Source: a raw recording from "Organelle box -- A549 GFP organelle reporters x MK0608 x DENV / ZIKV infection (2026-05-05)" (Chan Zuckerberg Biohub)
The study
Live A549 human lung adenocarcinoma cells carrying a GFP organelle marker and an mCherry virus reporter are imaged every 6 h on a spinning-disk confocal, with or without dengue or Zika virus, and with MK-0608 (an inhibitor of viral genome replication) or its solvent DMSO.

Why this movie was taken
It is one of 16 fields from well E3, uninfected with 30 µM MK-0608, a drug control beside uninfected and Zika-infected DMSO wells. Top left: GFP-SEC61B, endoplasmic reticulum (maximum projection, possibly not the whole cell depth). Top right: label-free phase, one plane. Bottom left: mCherry pAL17, a Zika translocation sensor; from general knowledge, such sensors are anchored in the endoplasmic reticulum and enter the nucleus once cut by the viral protease. Bottom right: merge, GFP green, mCherry magenta. Four frames, at 0, 6, 12 and 18 h after the first; 0.353 µm per pixel. Fluorescence is reduced in size, with gamma 0.7 and fixed contrast; the brightest parts can saturate. Bleaching, drift and focus are uncorrected. Cells can move, divide or detach unseen between frames, and fields of one well may overlap.

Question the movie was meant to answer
In uninfected cells given the drug, what do the endoplasmic reticulum marker, the virus sensor and the cells' shape and number look like over 18 h, and does anything change?

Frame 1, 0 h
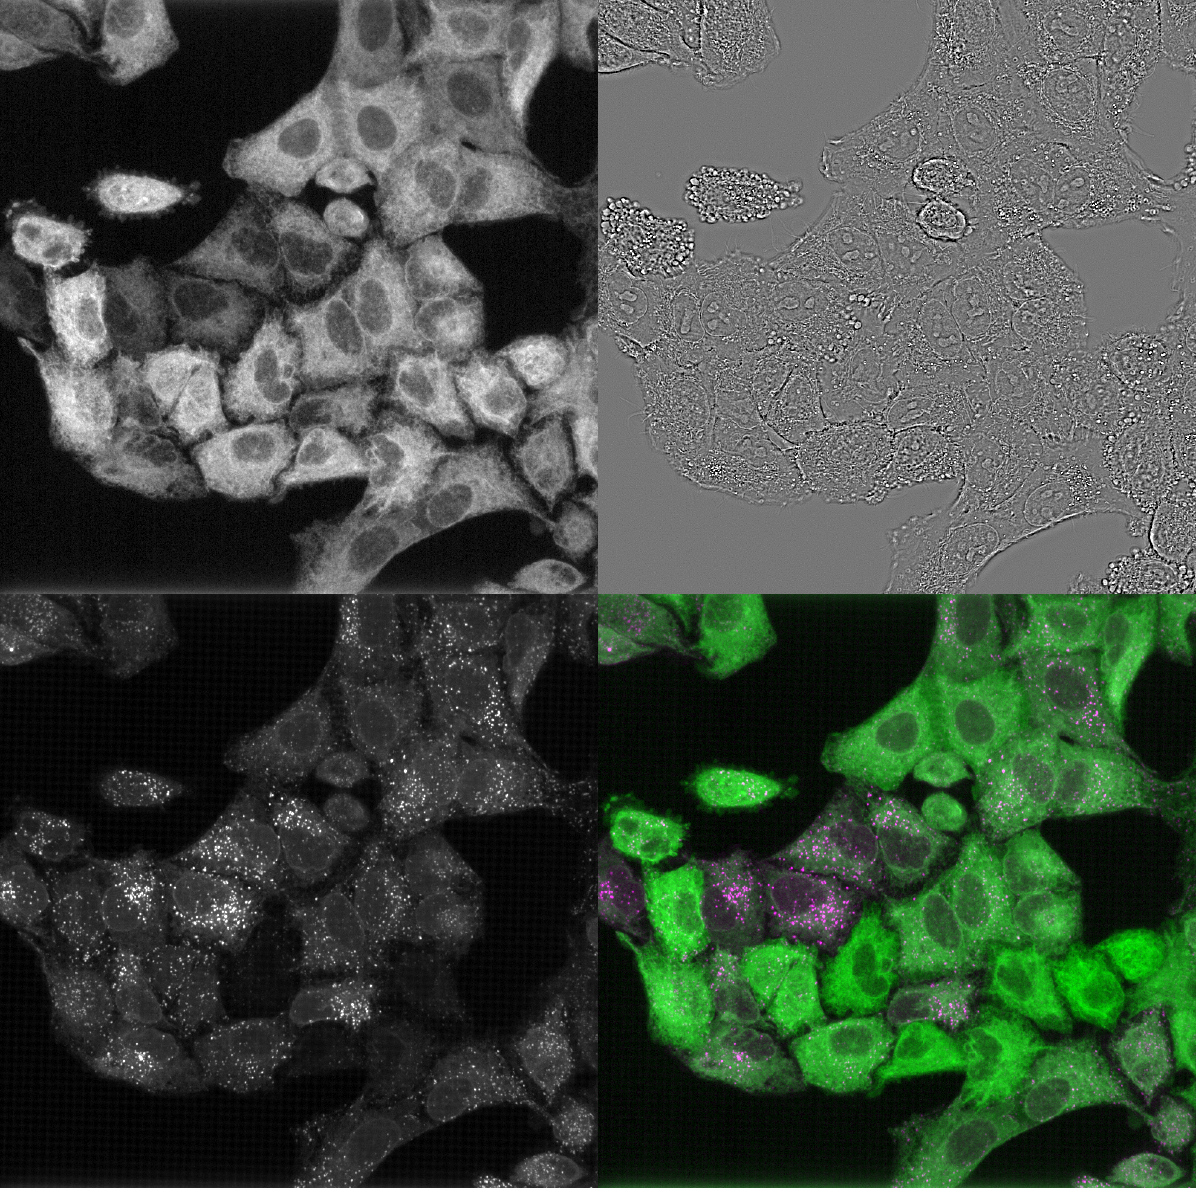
These A549 cells are lung epithelial tumour cells growing as a cohesive island. GFP-SEC61B, a subunit of the channel through which new proteins enter the endoplasmic reticulum (ER), marks that network as it spreads through the cytoplasm and continues into the nuclear envelope. The Zika sensor should stay tethered to the ER unless viral protease cuts it and frees mCherry to enter the nucleus. MK-0608 is a nucleoside analogue aimed at the viral RNA polymerase. With no virus present it has no viral target, so this well tests whether the drug alone harms cells or triggers the sensor.

At this first time point the ER looks intact: SEC61B fills the cytoplasm, rims many nuclei and is largely excluded from their interiors. Its level varies widely between neighbours, as does the sensor's, probably reflecting unequal expression, and some SEC61B-bright cells carry almost no sensor. Between bright puncta the sensor forms a weak haze with some nuclear rims. That haze is not purely ER-like: in clear interphase nuclei it is about as strong as in the cytoplasm, whereas SEC61B falls to about half. Some mCherry is therefore probably untethered, or haze from above and below adds in; this is the baseline against which cleavage must be judged, and no nucleus stands out brightly. The puncta are probably mCherry that has accumulated in lysosomes, or aggregates. Most cells are spread, with clear nucleoli in phase. Two small rounded neighbours in a gap may be recent daughters, while a few compact, granular cells at the island's edge could be poorly attached or stressed.

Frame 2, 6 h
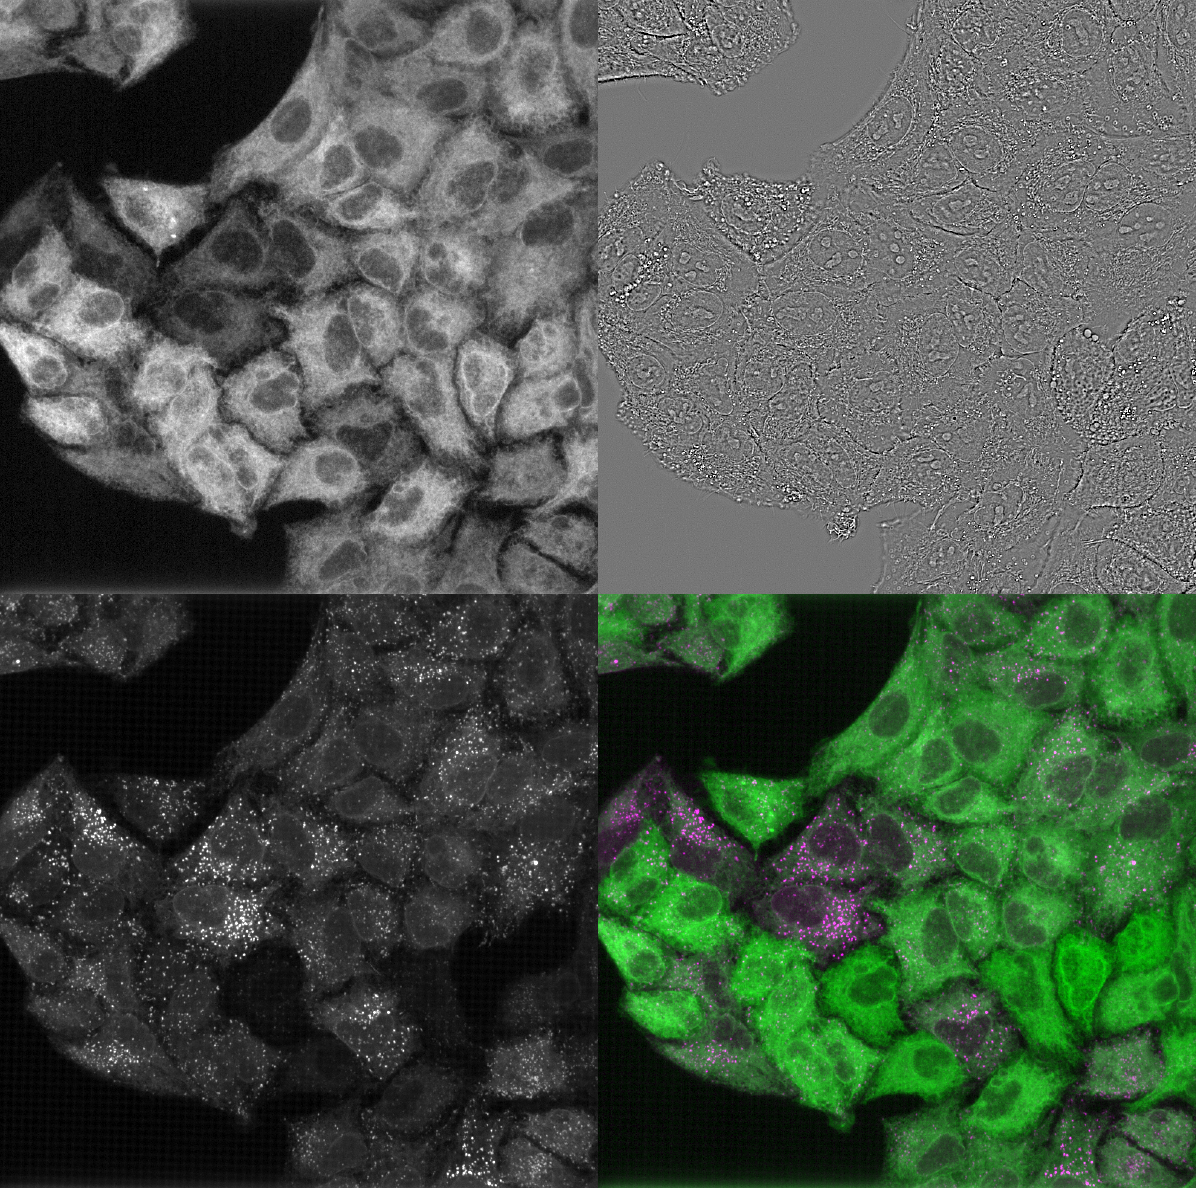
The cells are spreading and closing the gaps in their island, so 6 h in MK-0608 has not stopped them adhering and moving; the area they cover rises from about 65% to 78% of the field. The two small rounded neighbours have given way to flat cells with clear, SEC61B-rimmed nuclei, which fits daughters re-spreading after mitosis, though the division itself was not seen. The compact, granular cell that lay apart at the upper edge has probably become the broad triangular cell now touching the island, still granular in phase. That weakens my suggestion that such cells were stressed; they were more likely still attaching. Cells also fill the large gap on the opposite side, where growth and movement in from outside the field cannot be separated.

The ER remains a continuous network around the nuclei, without obvious collapse or large clumps. The sensor keeps its puncta and its weak haze, and no nucleus fills brightly. The faint nuclear haze is no stronger than at 0 h and still does not exceed the cytoplasm's, so it does not indicate new cleavage.

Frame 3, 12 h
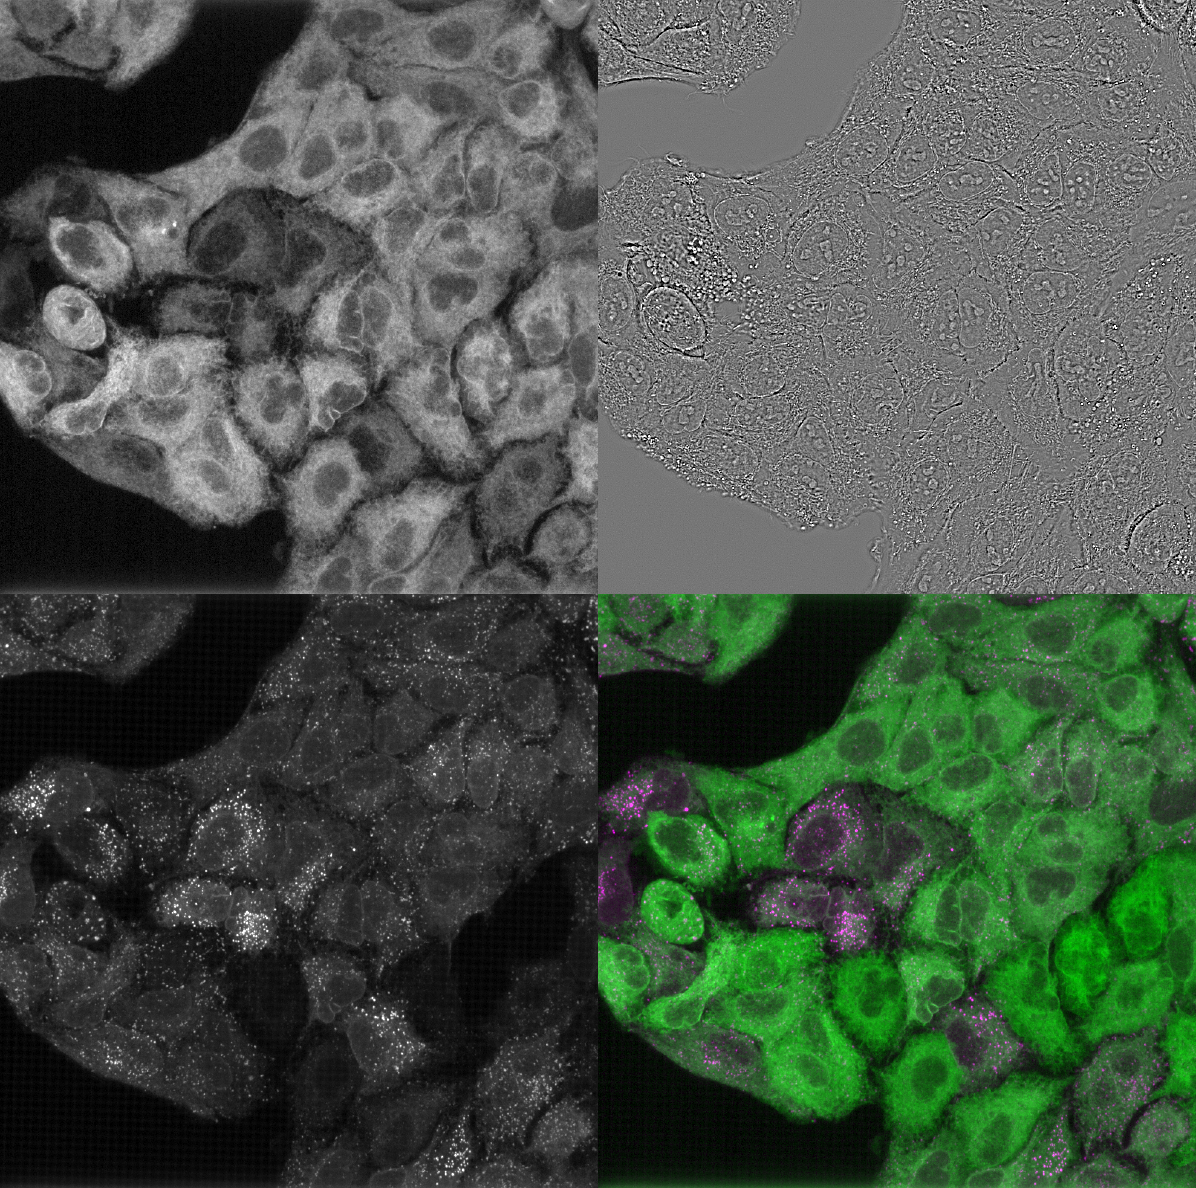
Gap closing has slowed, with cover rising only from about 78% to 81% of the field, but the island's margin is smoother and its cells are probably dividing, so mitosis appears possible after 12 h in MK-0608. The triangular cell at the upper edge has lost its gaps and most of its granules and now joins a continuous margin. Where one SEC61B-poor, sensor-rich cell lay at 6 h, two smaller abutting cells share that same combination, which fits a division between frames, though a neighbour moving in is possible.

Near the left edge, two SEC61B-bright cells have become compact. The rounder one has dense, layered ER around a small, irregular dark centre without a clear nuclear rim, and the sensor is excluded there too. That suggests mitosis, because in other human cells the ER is packed outside a membrane-poor zone holding spindle and chromosomes (PMC9066052), but a cell rounding under stress could look similar. Its oval neighbour keeps a large nuclear space, and refractile granules crowd that neighbourhood, as they did around compact cells at 0 and 6 h.

Some nuclei have lobed or folded envelopes, as several did from 0 h; crowding may contribute. Elsewhere the ER remains an open network, and the sensor stays in puncta and haze without filling nuclei, so nothing suggests cleavage.

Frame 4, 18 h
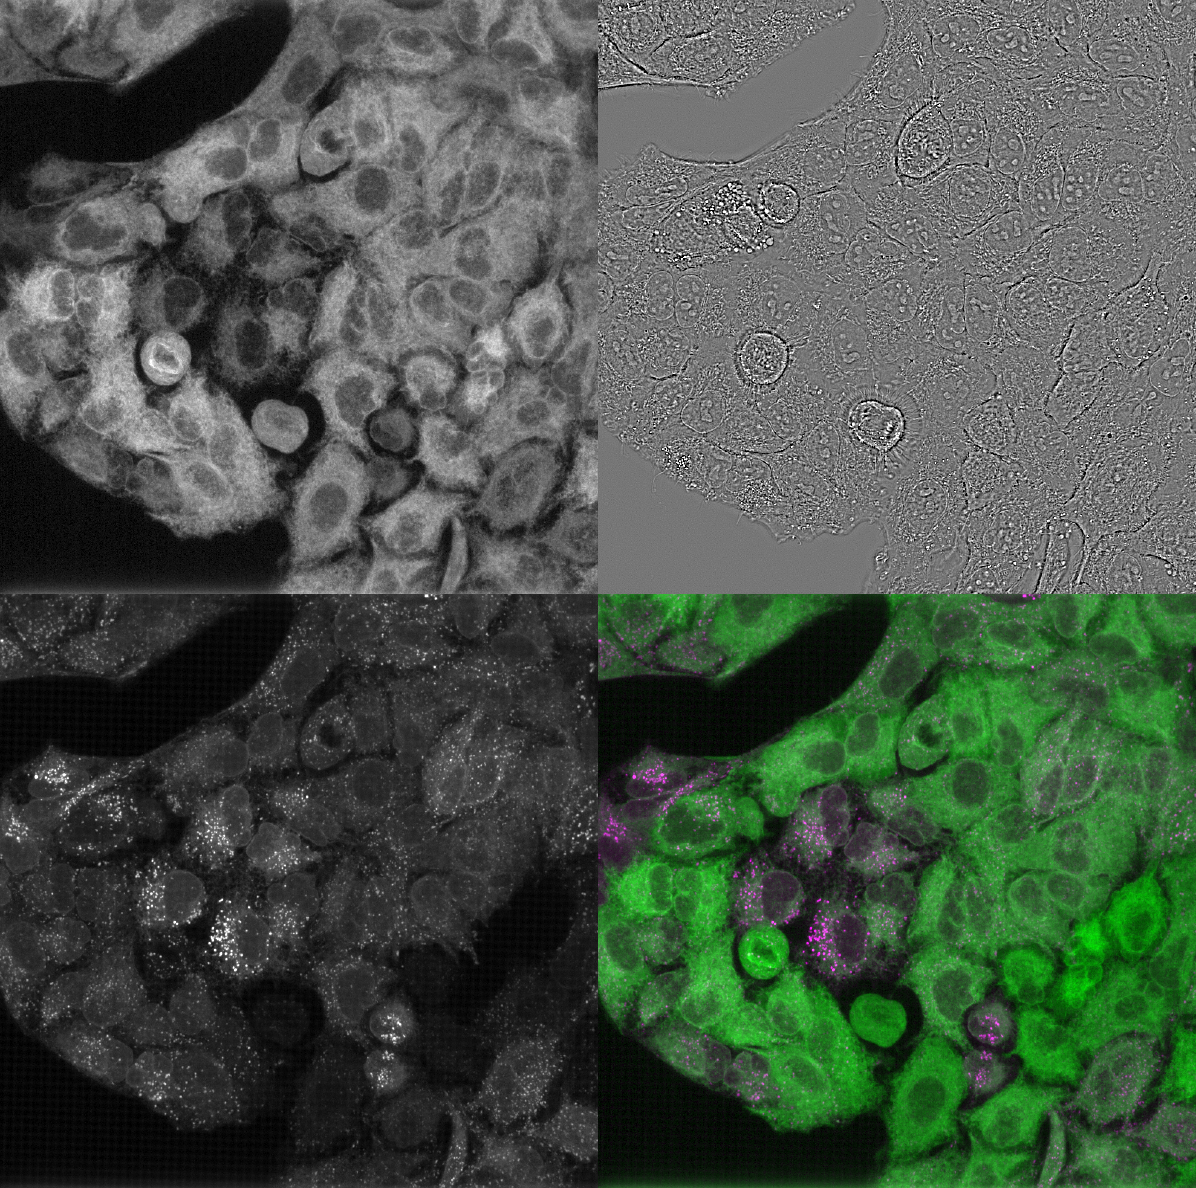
The cells are probably still entering mitosis after 18 h in MK-0608. Several have rounded up, two of them held by fine retraction fibres; one is bean-shaped with no clear dark nucleus, and another has dense SEC61B membranes around an irregular, dimmer centre. A third rounded cell, near the upper margin, has a sharper dark centre that excludes both SEC61B and sensor, as if membranes were kept away from chromosomes. Where the rounded SEC61B-bright cell lay near the left edge, a bright abutting pair now sits, which supports my mitosis reading, though the division fell between frames. A second bright pair on the opposite side of the island, and two small sensor-rich cells where one lay, also fit division. Folded nuclei in both bright pairs could reflect recent envelope reassembly or crowding, since such nuclei were common from 0 h and occur in DMSO fields.

Near the upper left margin, a granular cell with a large nucleus is probably the oval neighbour from 12 h. It and the next cell carry smooth, SEC61B-containing bulges, possibly blebs. Granules alone are weak evidence of drug stress: such cells were here at 0 h and occur in DMSO fields.

Most ER remains an open network. The sensor keeps its puncta, and its nuclear haze is no stronger than at 0 h, so there is no sign of cleavage.

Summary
These A549 cells grow as an epithelial island, spreading, joining neighbours and probably dividing while their ER is remodelled around each mitosis. At 0 h SEC61B marked ER throughout the cytoplasm and around nuclei; gaps remained, and some cells were compact or small and round. By 6 h those cells had probably spread, and cover had risen from about 65% to 78% of the field. It then rose slowly, to about 83% at 18 h. At 12 h one SEC61B-bright cell had rounded, with layered ER around a small dark centre that also excluded the sensor. At 18 h a bright pair lay nearby, and several other cells had rounded, two with retraction fibres. This fits repeated entry into mitosis, although no division was caught directly and a stress response could also round cells. The sensor stayed in cytoplasmic puncta and a weak haze shared by cytoplasm and nucleus. Smooth bulges beside a granular cell at 18 h are the main, weak hint of local stress.

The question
Over all four frames the interphase ER stays an open network with nuclear rims. In clear nuclei the sensor stays about level with the cytoplasm (ratio 0.97 at 0 h, 0.90 at 18 h), so I see no sign of cleavage. In a Zika-infected DMSO field, by contrast, many nuclei fill brightly by 12 h and SEC61B gathers into bright clumps. Shape and number do change: cells spread, pack and round, and roughly 45 cells at 0 h become roughly 65 by my count, through division, migration or both. Mean SEC61B brightness falls by about 13%; two uninfected DMSO fields lose 16–18%, so spreading or bleaching can explain it. Those fields also gain cover and contain granular cells, lobed nuclei and, in one, several rounded cells at 18 h. Thus 30 µM MK-0608 causes no obvious widespread damage here, in line with the same compound's 50% cytotoxic concentration above 357 µM in Vero cells (PMC4862633). A few fields cannot exclude slower growth, delayed mitosis or subtle ER change.

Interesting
1. Rounded cells are commoner at 18 h than at 12 h, but a DMSO field shows the same rise and another drug-treated field shows no obvious rounding at 18 h. Ordinary clustering of divisions is therefore likelier than drug-slowed mitosis; moderate confidence, from few cells. Imaging every 5–10 min with a DNA dye, in drug and DMSO, would time mitosis and detect death.

2. SEC61B-poor, sensor-rich cells recur as neighbours in the island's centre, including small pairs at 12 and 18 h. Related cells may inherit their expression levels. I am confident of the mosaic, but only moderately of inheritance. Lineage tracking and sorted clones would test it.

3. Sensor puncta often gather on one side of the nucleus, where SEC61B is not correspondingly concentrated. They may be lysosomes holding degraded sensor, since mCherry stays fluorescent there (PMC3931630), or aggregates. The clustering is clear, its identity a guess. LysoTracker or LAMP1 staining, plus blocking ER-phagy, would distinguish these.

4. Nuclei hold sensor haze without any virus, although SEC61B is reduced there. Unanchored mCherry could cause this, as mCherry has been seen in nuclei of uninfected HeLa cells (PMC13399571), or out-of-focus light. A cleavage-site mutant of the sensor would set the true baseline.

